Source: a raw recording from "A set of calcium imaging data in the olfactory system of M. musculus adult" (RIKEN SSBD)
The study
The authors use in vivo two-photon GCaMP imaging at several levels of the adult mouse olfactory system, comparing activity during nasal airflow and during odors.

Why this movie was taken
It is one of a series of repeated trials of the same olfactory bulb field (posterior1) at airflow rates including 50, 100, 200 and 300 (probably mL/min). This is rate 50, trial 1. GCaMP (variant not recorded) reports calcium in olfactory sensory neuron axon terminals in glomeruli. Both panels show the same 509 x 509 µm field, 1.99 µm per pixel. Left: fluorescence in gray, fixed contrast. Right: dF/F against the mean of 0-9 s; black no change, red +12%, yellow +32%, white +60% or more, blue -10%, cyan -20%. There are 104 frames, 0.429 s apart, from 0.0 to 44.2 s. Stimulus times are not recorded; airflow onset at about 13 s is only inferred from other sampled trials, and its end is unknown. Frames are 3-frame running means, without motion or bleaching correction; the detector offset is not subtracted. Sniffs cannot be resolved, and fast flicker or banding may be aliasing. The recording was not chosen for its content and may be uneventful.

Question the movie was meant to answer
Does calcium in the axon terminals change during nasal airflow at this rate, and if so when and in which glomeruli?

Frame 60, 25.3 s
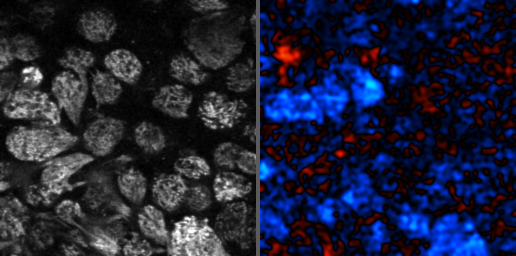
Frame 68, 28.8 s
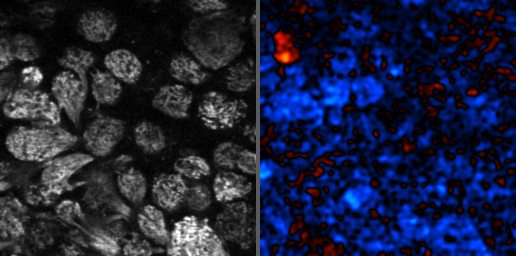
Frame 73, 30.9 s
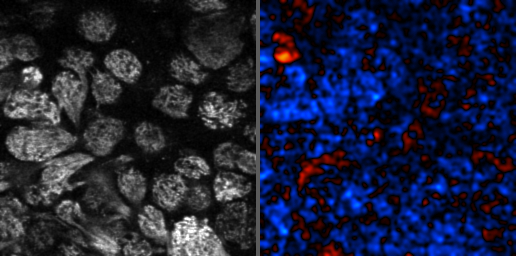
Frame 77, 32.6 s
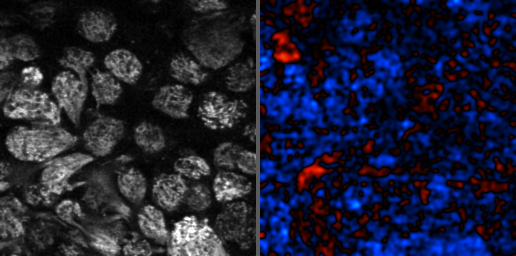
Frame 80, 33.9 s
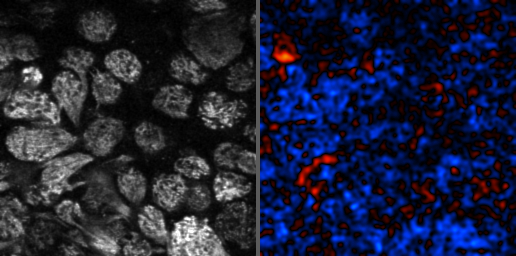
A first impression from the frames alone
One late, long-lasting responder outside the early group, active unevenly inside its outline. Frames show a rise appearing at about 22 s, strong from 26 to 36 s and waning after about 41 s, long after early excitation ended. The hot spot is not fixed: upper and lower parts are both raised at 26-30 s, whereas the lower edge dominates at 33.9-36.0 s. Earlier notes report a similar, usually weaker late rise in other trials. Inference: an offset or rebound response, slow arrival of an odour trace, or release from presynaptic inhibition could do this. The start slightly before the probable flow end argues against a pure offset response unless flow ended earlier.

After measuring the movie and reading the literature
One glomerulus brightens when airflow apparently stops
One dim glomerulus in a mouse olfactory bulb stays quiet while air flows through the nose, then brightens by about 12-21% for ten seconds or more from about when the flow seems to stop, in five of six recordings of the same spot in one animal's field; whether the stopping of the flow causes it is untested.

What could not be tested comes first: there is no stimulus trace, flow duration was never varied and there is no z-stack. So the late brightening is established as a repeatable signal, while its cause is not.

The dim glomerulus at upper left really does brighten late. In the main trial it is flat or slightly dimmer while others are excited, creeps up from about 20 s, rises steeply near 24 s, stays about 20% up from 25 to 31 s and has mostly decayed by 42 s. None of 315 other tiles matches it after removing the field median. The ring around it is flat. Activity is uneven: the upper part fades before the lower. The hot spot does not travel; the pattern is stable within the late window (r = 0.95).

The rise appears in 5 of 6 trials: four of four at rate 50 and one of one at rate 100 (raw +0.12 to +0.21), but not in the one rate-300 trial opened (+0.03). It exceeds every other tile in 4 of 6; in 50_2 the whole field steps up. The rate-300 absence is weak evidence, because that trial seems to lie in a slightly different plane.

Timing favours flow end. Excitation elsewhere collapses near 24-24.5 s at rates 100 and 300, and a suppressed glomerulus recovers steeply at 22.7-25.3 s in low-flow trials. The target's half-rise is 23.2-25.7 s. I infer that flow ended near 23-24 s, which removes most of the first reader's objection to an offset response. Against this, target timing does not follow recovery timing from trial to trial (r = -0.02, n = 5), and a ten-second delay from onset would look the same.

Rebound from inhibition is not supported: relative to a neutral glomerulus the target is not suppressed during flow in any of 6 trials. Presynaptic release remains possible but untested. An axial shift remains open: target brightness varies by up to 20% between trials and late patterns sometimes resemble those differences. The running mean cannot create a ten-second event.

The nearest paper opened, PMC13066794, reports persistent OFF activity after odours in mouse mitral/tufted dendrites. What is left as new is a similar late rise in sensory terminals with airflow, in one glomerulus of one field. The source paper was not found. It is a modest finding; varying flow duration would settle it.

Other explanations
1. Delayed response locked to flow onset (late odour trace or slow adaptive change), about 23%. For: cannot be separated from offset at fixed duration; creep at about 20 s in trial 1. Against: a trace should not vanish at higher flow, but that rests on one trial with a possible plane difference. 
2. Slow axial or lateral shift after flow, about 12%. For: small shifts accompany flow (up to 0.24 px); 50_2 has a field-wide step; target baseline differs by up to 20% between trials; the late pattern correlates with between-trial baseline differences at up to |r| = 0.64-0.81 in the five positive trials, though medians are 0.25-0.52, maxima over 15 comparisons. Against: in 4 of 6 trials no other tile changes as much; between-trial dimming of the target was within about 1.5 robust SD of the field, unlike the isolated late rise; xy shifts give at most 1.7%. No z-stack, so not excluded. 
3. Bleed-through from neighbours or neuropil, about 2%. Against: in the main trial neighbours fall and the ring is flat. 
4. Spontaneous or noise, about 3%. Against: similarly timed in 5 of 6 trials.

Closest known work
Nearest opened: PMC13066794 (passages): mouse mitral/tufted glomerular dendrites show persistent, inverted OFF responses after odours, including rebound excitation. Same: late, lasting, glomerulus-specific activity after a stimulus. Differs: postsynaptic cells and odours; authors say sensory neuron activity largely ceases after odour offset. Left as new: a similar late rise in sensory terminals, with airflow, in one glomerulus. 
PMC6768483 (opened, passages): OSN glomeruli respond to clean-air flow and vacuum rates; dorsal ones mildly suppressed at intermediate pressure changes. Same: flow-dependent OSN signals. Differs: no late rise seen in passages read. 
PMC13116878 (opened, passages): basal and airflow-dependent glomerular activity; no late rise seen in passages read. 
PMC7335155 (opened, passages): OSN odour antagonism; different question. 
PMC4585128 (opened): no match for offset or rebound. 
PMC5960692 (not opened; abstract): post-stimulus calcium in Drosophila ORN axons; differs in species and stimulus.

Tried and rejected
Watershed merged the target with the bright glomerulus; its ranks and late values were discarded for an ellipse and tile ranking. Piecewise onset fits in a check hit search limits; not used. HotBL's steepest fall at 19-21 s in rate-50 trials is an adapting response or search limit, not flow end. High-pass structure correlation did not discriminate a focus change: it falls similarly in all trials. Trial-wise locking test gave r = -0.02, n = 5: no support, low power. Between-trial baseline differences as a focus surrogate were inconclusive. Processing: a 3-frame running mean blurs about 1 s and cannot create a rise lasting over 10 s; it may advance onset by under 0.5 s. Single-plane imaging and absent motion correction could create it only through axial movement. dF/F of a dim structure is offset-sensitive, but raw signal also rises, 28.1 to 33.0. Colour display is not the basis: measured on the gray panel.

